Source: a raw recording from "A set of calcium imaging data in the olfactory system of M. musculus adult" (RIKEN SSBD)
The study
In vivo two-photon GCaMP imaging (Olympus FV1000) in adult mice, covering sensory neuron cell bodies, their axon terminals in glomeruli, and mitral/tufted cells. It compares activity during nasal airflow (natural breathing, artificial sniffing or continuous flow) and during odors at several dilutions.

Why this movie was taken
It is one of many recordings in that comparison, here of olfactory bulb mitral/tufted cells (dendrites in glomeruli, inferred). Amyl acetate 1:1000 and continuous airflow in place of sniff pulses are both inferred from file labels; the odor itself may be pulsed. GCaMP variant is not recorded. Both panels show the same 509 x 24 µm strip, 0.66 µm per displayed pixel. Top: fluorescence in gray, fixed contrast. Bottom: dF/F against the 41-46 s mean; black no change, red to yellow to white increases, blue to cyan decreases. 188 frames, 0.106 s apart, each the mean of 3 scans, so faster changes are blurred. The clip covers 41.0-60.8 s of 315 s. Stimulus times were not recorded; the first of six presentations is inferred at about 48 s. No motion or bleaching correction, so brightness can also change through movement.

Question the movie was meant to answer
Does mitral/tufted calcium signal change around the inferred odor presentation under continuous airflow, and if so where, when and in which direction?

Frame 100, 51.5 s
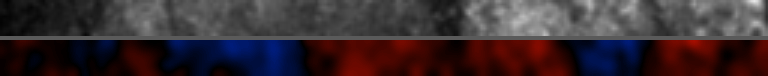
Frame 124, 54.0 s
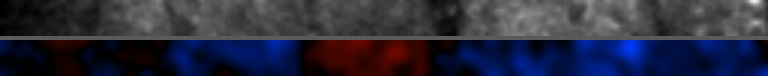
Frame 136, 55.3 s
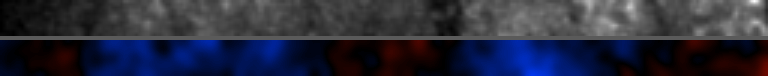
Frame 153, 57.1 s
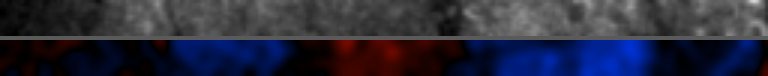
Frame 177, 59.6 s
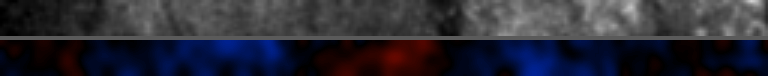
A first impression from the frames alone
One glomerulus pauses after two sharp waves, then re-excites from its middle and stays raised for about 10 s. Seen: this territory responds early and strongly (49.2-49.5 s), gives a half-size second wave, and sits at or slightly below its mean at 50.5-50.6 s. From about 50.9 s it rises again from its middle, reaches both borders in about 0.5 s and nears 50% above its mean at 52.4 s. It stays mostly 10-25% up to 60.8 s with brief lapses. The elevation stops at fixed borders while neighbours are at or below their means, so a shift of the whole field is a poor explanation. Established: tufted cells tend to fire earlier than mitral cells, and external tufted cells can burst. Inference: a second cell population, lingering odor in the mucus acting on a sensitive receptor, or a persistent local network state. The pause argues against a simple decay tail. Whether presynaptic input pauses too is unknown.

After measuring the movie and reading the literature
One glomerulus pauses, then stays mildly active
In one recording of a mouse's olfactory bulb, one patch about 80 micrometres wide gave two quick bursts, probably to an odor, fell back to baseline for about a third of a second, then brightened again and stayed slightly raised to the end of the clip while four of the six other patches measured dimmed.

The deciding tests cannot be run: this is one presentation, without stimulus times, air-only trials, a calcium-independent channel or terminal imaging. Repetition and cause are untested.

Mitral and tufted dendrites fill each glomerulus, so its calcium signal reports output neurons sharing one receptor's input. Several territories here give two brief waves about 0.7 s apart. One of seven, on the dim side of the widest gap, then behaves differently. It falls to baseline for about three frames, rises from 50.9 s, peaks at 52.45 s, and is above its mean in 91 of 91 frames after 51.2 s, with all 14 blocks inside it raised. It relaxes to a plateau that has not ended at clip end. Four of six other territories dim, one is unchanged, and a distant one, A, rises faintly.

The size needs correcting. The gray panel gives 47% at the peak, the colour panel 18%; the first probably exaggerates, the second understates. The tail is 5-8% on the colour panel.

Two parts of the description weaken. The whole-territory pause lies within the pre-stimulus range; only the edges reach its limit, and the middle does not dip. The middle leads the edges by 0.42 s, but the interval runs from 0.00 to 0.64 s, and finer bins are not ordered. Outward travel is not shown.

Movement is an unlikely cause. The late map follows the wave-1 territory, not resting brightness, and in-plane drift is far too small. Regression on the other territories leaves the rise, but is a weak test. An axial shift or blood volume could add to the faint tail. Scan averaging, blur and choice of baseline cannot create it; the excerpt hides its end and repetition.

The best reading is a real, local late phase of an ordinary complex mitral/tufted response (0.73). Odor duration is unrecorded, so the peak may fall during the odor. The faint rise in A and small bumps in A and F near 52.4 s favour shared residual input; the fall in B goes against it. A circuit source stays open: in the nearest opened paper, PMC6597857, mitral responses can be multiphasic and outlast sensory input. Slow glutamate after odor offset shows such drive can also arrive with the input. Nothing identifies a second cell population.

The record has no paper text; the likely source was not found, and the odor-afterimage paper could not be opened. What remains new is a single instance in one glomerulus. The other five presentations, with terminal imaging, would decide.

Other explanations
Rivals 1-3 divide the cases in which the late phase is real; together with 4 they add to about 0.9, the rest being unknown.

1. Odor still present, or lingering in mucus. For: T is among the earliest and strongest responders, A (also early) has a faint late rise, A and F bump near 52.4 s; odor duration is unrecorded. Against: B, also a strong responder, falls (-0.052); the pause needs an extra step. About 0.40.

2. Circuit-generated late excitation (external tufted or second cell group, slow mitral depolarisation, rebound). For: gap then re-rise; published multiphasic M/T responses that outlast sensory input; edge dip at the limit of noise. Against: no cell identity, no input recording, the middle did not dip. About 0.30.

3. Odor OFF response. For: 2% of glomerular regions in one study. Against: offset time unknown, and T also has a strong ON response. About 0.08.

4. Focus shift, tissue movement or blood volume. For: 4 of 6 other territories dim over the same seconds; axial shift is not excluded; texture correlation in T falls from 0.95 to 0.89-0.93, as in C and D. Against: map equals the wave-1 territory, in-plane motion is far too small. About 0.13 for the whole late phase; it could add part of the final 5-8%.

5. Indicator decay tail. Excluded as sole cause by the return to baseline.

6. Outward spread from the middle. Lag 0.42 s, interval 0.00-0.64 s, middle already higher in the pause, bins unordered. About 0.1, compatible with 1 or 2.

7. Processing. Averaging 3 scans (0.106 s) and a 4 um blur cannot create a rise of seconds across 80 um. Taking 41-46 s as baseline is not the cause: against 46-49 s the late rise in T is +0.075. The black cut or offset changes the size, not the sign. The 24 um strip is one optical slice, so activity above or below it is unseen. The excerpt hides how long the tail lasts and whether it repeats.

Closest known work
NEAREST OPENED: PMC6597857 (passages). Two-photon GCaMP of mouse mitral and tufted cells with artificial inhalation. Same: multiphasic excitation, and mitral responses that outlast sensory input, often beyond 4 s, with intrinsic properties or external tufted cells suggested. Differs: inhalation-triggered averages of cells. Left as new: only the setting, one glomerulus in one trial under inferred continuous airflow, with a return to baseline before the sustained phase and 4 of 6 other territories dimming.

PMC8059884 (passages opened): glutamate imaging on M/T dendrites. Same: prolonged increases returning slowly after odor offset, differing between glomeruli for one odor, so prolonged drive can be present at the input. Differs: glutamate; no pause then re-rise in the passages read.

PMC3578271 (passages opened): juxtaglomerular imaging; OFF responses in 2% of glomerular regions, isoamyl acetate among the odors. Differs: cell type; offset-locked.

PMC3610170 (passages opened): M/T glomerular imaging; apparent offset responses can come from sniff bursts. A caution, though airflow here is thought to be continuous.

PMC8275716 (passages opened): M/T fiber photometry with spikes; not glomerulus-specific.

PMC3761593 (Patterson 2013, odor afterimage; tried, not in the open collection) and Matsumoto 2009 (persistent mitral discharge; seen only as a citation): by title the nearest precedents; not read.

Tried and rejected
- In-plane motion: shifts up to 1.5 px change T by under 1%. Axial motion could not be tested directly.
- Common fluctuation of all territories: a late residual remains, but the test is weak.
- Repeated frames or saturation: none that matter.
- Copy of resting texture: r 0.00 to -0.38, against 0.94-0.97 with the wave-1 map.
- Rhythm in the late phase of T: none dominant (0.32 Hz holds 0.19 of power).
- Suppression of the whole territory in the pause: within pre-stimulus range; only the edges reach its limit.
- Centre-to-edge travel: lag not secure, bins unordered.
- Indicator tail: trough precedes the rise.
- Positive control: the same measures find both waves in T and a slow decline in D that crosses zero without a gap.

